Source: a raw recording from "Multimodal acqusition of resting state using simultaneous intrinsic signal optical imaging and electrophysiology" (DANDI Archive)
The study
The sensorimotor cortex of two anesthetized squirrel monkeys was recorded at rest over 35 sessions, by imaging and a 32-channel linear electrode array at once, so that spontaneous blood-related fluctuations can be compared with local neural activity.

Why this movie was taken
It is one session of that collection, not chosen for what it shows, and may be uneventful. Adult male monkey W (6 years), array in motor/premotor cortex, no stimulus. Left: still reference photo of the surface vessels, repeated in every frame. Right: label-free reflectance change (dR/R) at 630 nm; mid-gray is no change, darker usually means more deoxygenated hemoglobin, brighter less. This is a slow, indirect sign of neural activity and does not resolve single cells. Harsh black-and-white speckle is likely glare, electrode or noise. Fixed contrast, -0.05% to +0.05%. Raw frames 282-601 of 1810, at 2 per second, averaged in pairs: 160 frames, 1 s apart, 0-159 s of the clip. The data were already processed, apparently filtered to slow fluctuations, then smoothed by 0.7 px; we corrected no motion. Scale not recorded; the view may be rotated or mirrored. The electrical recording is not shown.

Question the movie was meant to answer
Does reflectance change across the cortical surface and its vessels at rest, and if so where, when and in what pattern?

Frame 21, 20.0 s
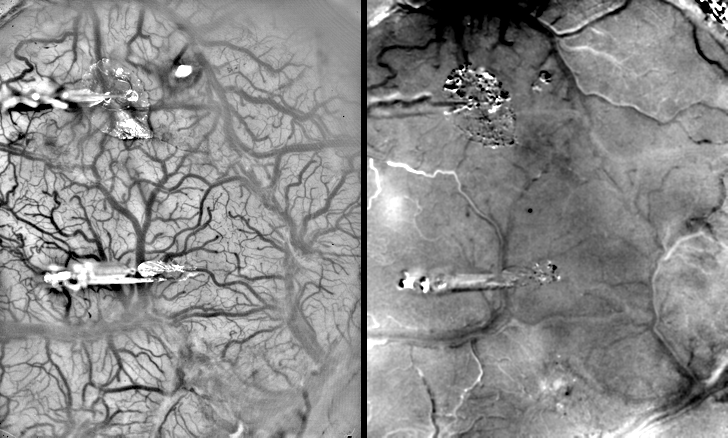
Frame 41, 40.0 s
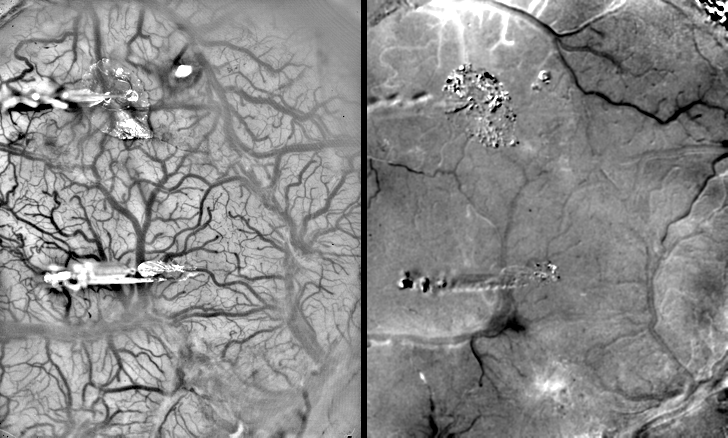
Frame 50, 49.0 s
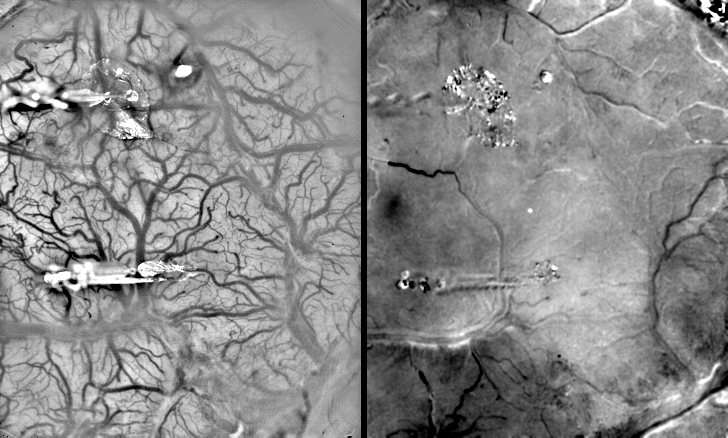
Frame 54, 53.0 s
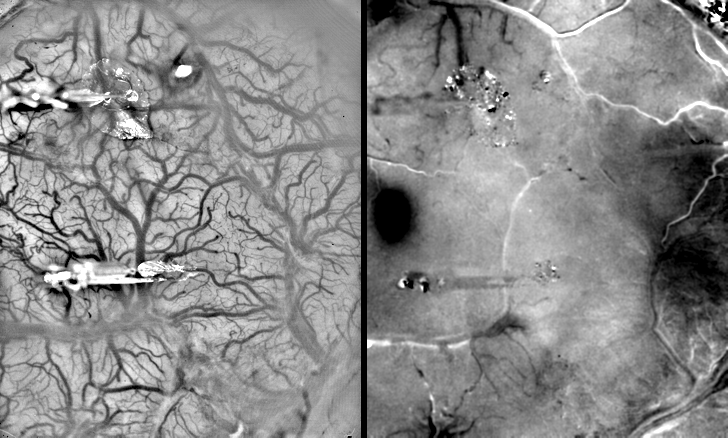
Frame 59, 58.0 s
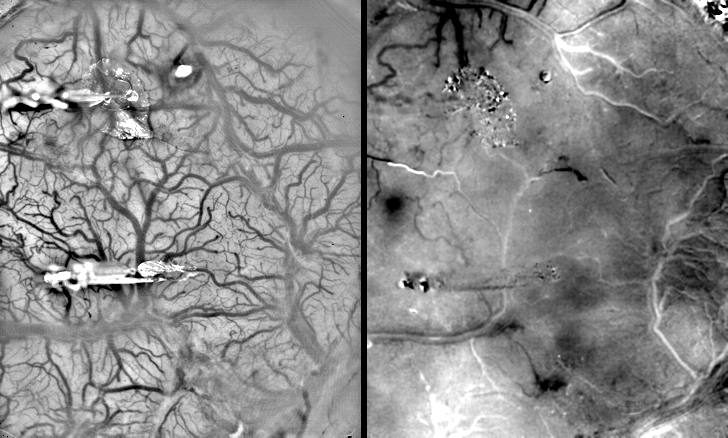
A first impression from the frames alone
A bank-side lane of the trunk repeatedly takes the oxygenation of the tributaries entering on that side. Seen: the near-bank lane is bright around 13 s, 45 s and 136 s when tributaries entering there are bright or have just been so. It is black around 27-31, 62-68 and 118 s, clearly matched by a black tributary at 62-63 and 118 s. The rest of the trunk often has the opposite polarity, set by the central stem. At 45 s the lane is bright while its tributaries are darkening, so the match is not perfect. Established: low-Reynolds-number blood streams mix poorly. Inference: surface veins can be read as parallel lanes, each reporting a different tissue territory. Recurrence in both polarities is harder to explain by a single motion edge.

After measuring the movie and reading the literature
A strip beside a brain vein changes separately
A strip along one edge of a large monkey brain vein brightens and darkens on its own, but it breaks at fixed points and in this movie follows the branch said to feed it only weakly, so it may be a small vessel lying against the vein rather than a stream of blood inside it; this was not directly tested.

The first reader saw one bank of a transverse surface vein change apart from the rest and proposed that it carries blood from tributaries joining there. The decisive tests, two-wavelength oximetry or dye, cannot be made on these films, and the order test I could make is mixed.

The strip is there, in both polarities, with three to four times the signal of the trunk core. A fitted motion model removes at most 2% of it here, although motion time courses correlate with up to 28%, so motion may contribute. It appears as a segmented strip in two of four films of this animal (this one and rec_16217875), partly in rec_16217873 and not in the softer rec_16217860.

The claimed match to tributaries is unreliable. In this film the right-hand segment follows the right tributary weakly (0.34), not above chance after local tissue is removed (0.26), and agrees in sign in 60% of strong frames. Around 45-51 s the strip is bright while that tributary turns black. The left segment does follow the left tributary (0.68). In 875 the right-hand match is strong (0.85) and in 873 moderate (0.51). So strip and neighbours are related, but not regularly enough to read one as the other's outflow.

The form favours a separate small vessel. The strip ends abruptly and resumes beyond a gap with the same signal in two films (high-passed 0.93 and 0.68), and the photograph shows a separate dark band along the bank at the left in three of three films. Against this, the two segments are unrelated in 873, opposite signs in 875 vanish after broad signals are removed, and a crossing vessel could hide a continuous stream. The right segment leads the tributary in raw signals in three of three films but in only two after tissue removal, reversing here; the middle segment does not lead in the other two. I no longer count timing for either side. Upstream-travelling dilation (PMC7481125) is a further reason.

I put a separate vessel at about 60% and a venous stream at about 20%. Artery or vein is undecided. Slow filtering and one-second averaging before we received the data could inflate correlations and shift lags; they are unlikely to create a strip that stops at the same anatomical gap in two sessions.

Vessel-specific optical signals are known (PMC11931294). What is left is one anatomical example in one animal. Fainter streaks within the trunk, in three of three measured films, are a better place to test for unmixed streams.

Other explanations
1. Laminar venous stream along the bank (first reader): about 20%. For: C matches the right tributary in 875 and 873, A and B match the left tributary in main. Against: weak right-hand match in main, 60% polarity agreement, gaps with the same signal beyond. 
2. Image motion at a steep photo edge: about 10%. For: lane lies on that edge and gaps where the edge is interrupted; motion time courses correlate with up to 28% of lane variance in main. Against: fitted motion removes 0-2%; no matching opposite-bank lane.
3. One-sided change of trunk width or wall: about 5%. Against: no paired lane.
4. Shared tissue signal: contributes in all movies but leaves C vs tributary 0.78-0.80 in 875.
The remaining 5% is unassigned.

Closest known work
Nearest opened: PMC11931294 (passages), mouse optical spectroscopy with artery, vein and draining-vein regions having different time courses. Same: vessel-specific optical signals. Different: locomotion, several wavelengths, one region per vessel. Left as new here: only a one-sided, segmented strip beside one vein, of undetermined nature.
PMC10622145 (passages): 630 nm intrinsic imaging of macaque motor cortex; vessels darken separately from tissue, vessel pixels excluded. Same light, awake task, no lanes.
PMC7481125 (passages): dilation travels upstream in mouse pial arteries; shows why lag does not fix flow direction.
PMC12096159 (abstract only): spontaneous arteriolar oscillation in mouse.
Searches for unmixed venous oxygen streams found nothing on point.

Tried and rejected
The lead of lane over tributary, which I first took as 9 of 9, is dropped as evidence: the nine were three positions on one vessel in three movies, and it reverses in main after tissue removal and is absent for segment B. Segment A vs left tributary lags vary in sign (+0.9, -2.5, -0.2 s). Lane-stem opposition as a general rule: not reproduced.
Processing: the dR/R is already filtered to slow fluctuations, which inflates correlations and can distort lags; frames are averaged to 1 s, so sub-second order is lost; 0.7 px smoothing and my high-pass blur neighbours and narrow bands. One 160 s excerpt of each recording was used. Segment A is near or at the display limit in 15% of frames. Vessel regions were snapped to the strongest ridge and hand-offset between movies, unreliable for B and C in 873. The photo is 5 px offset from the data in main.

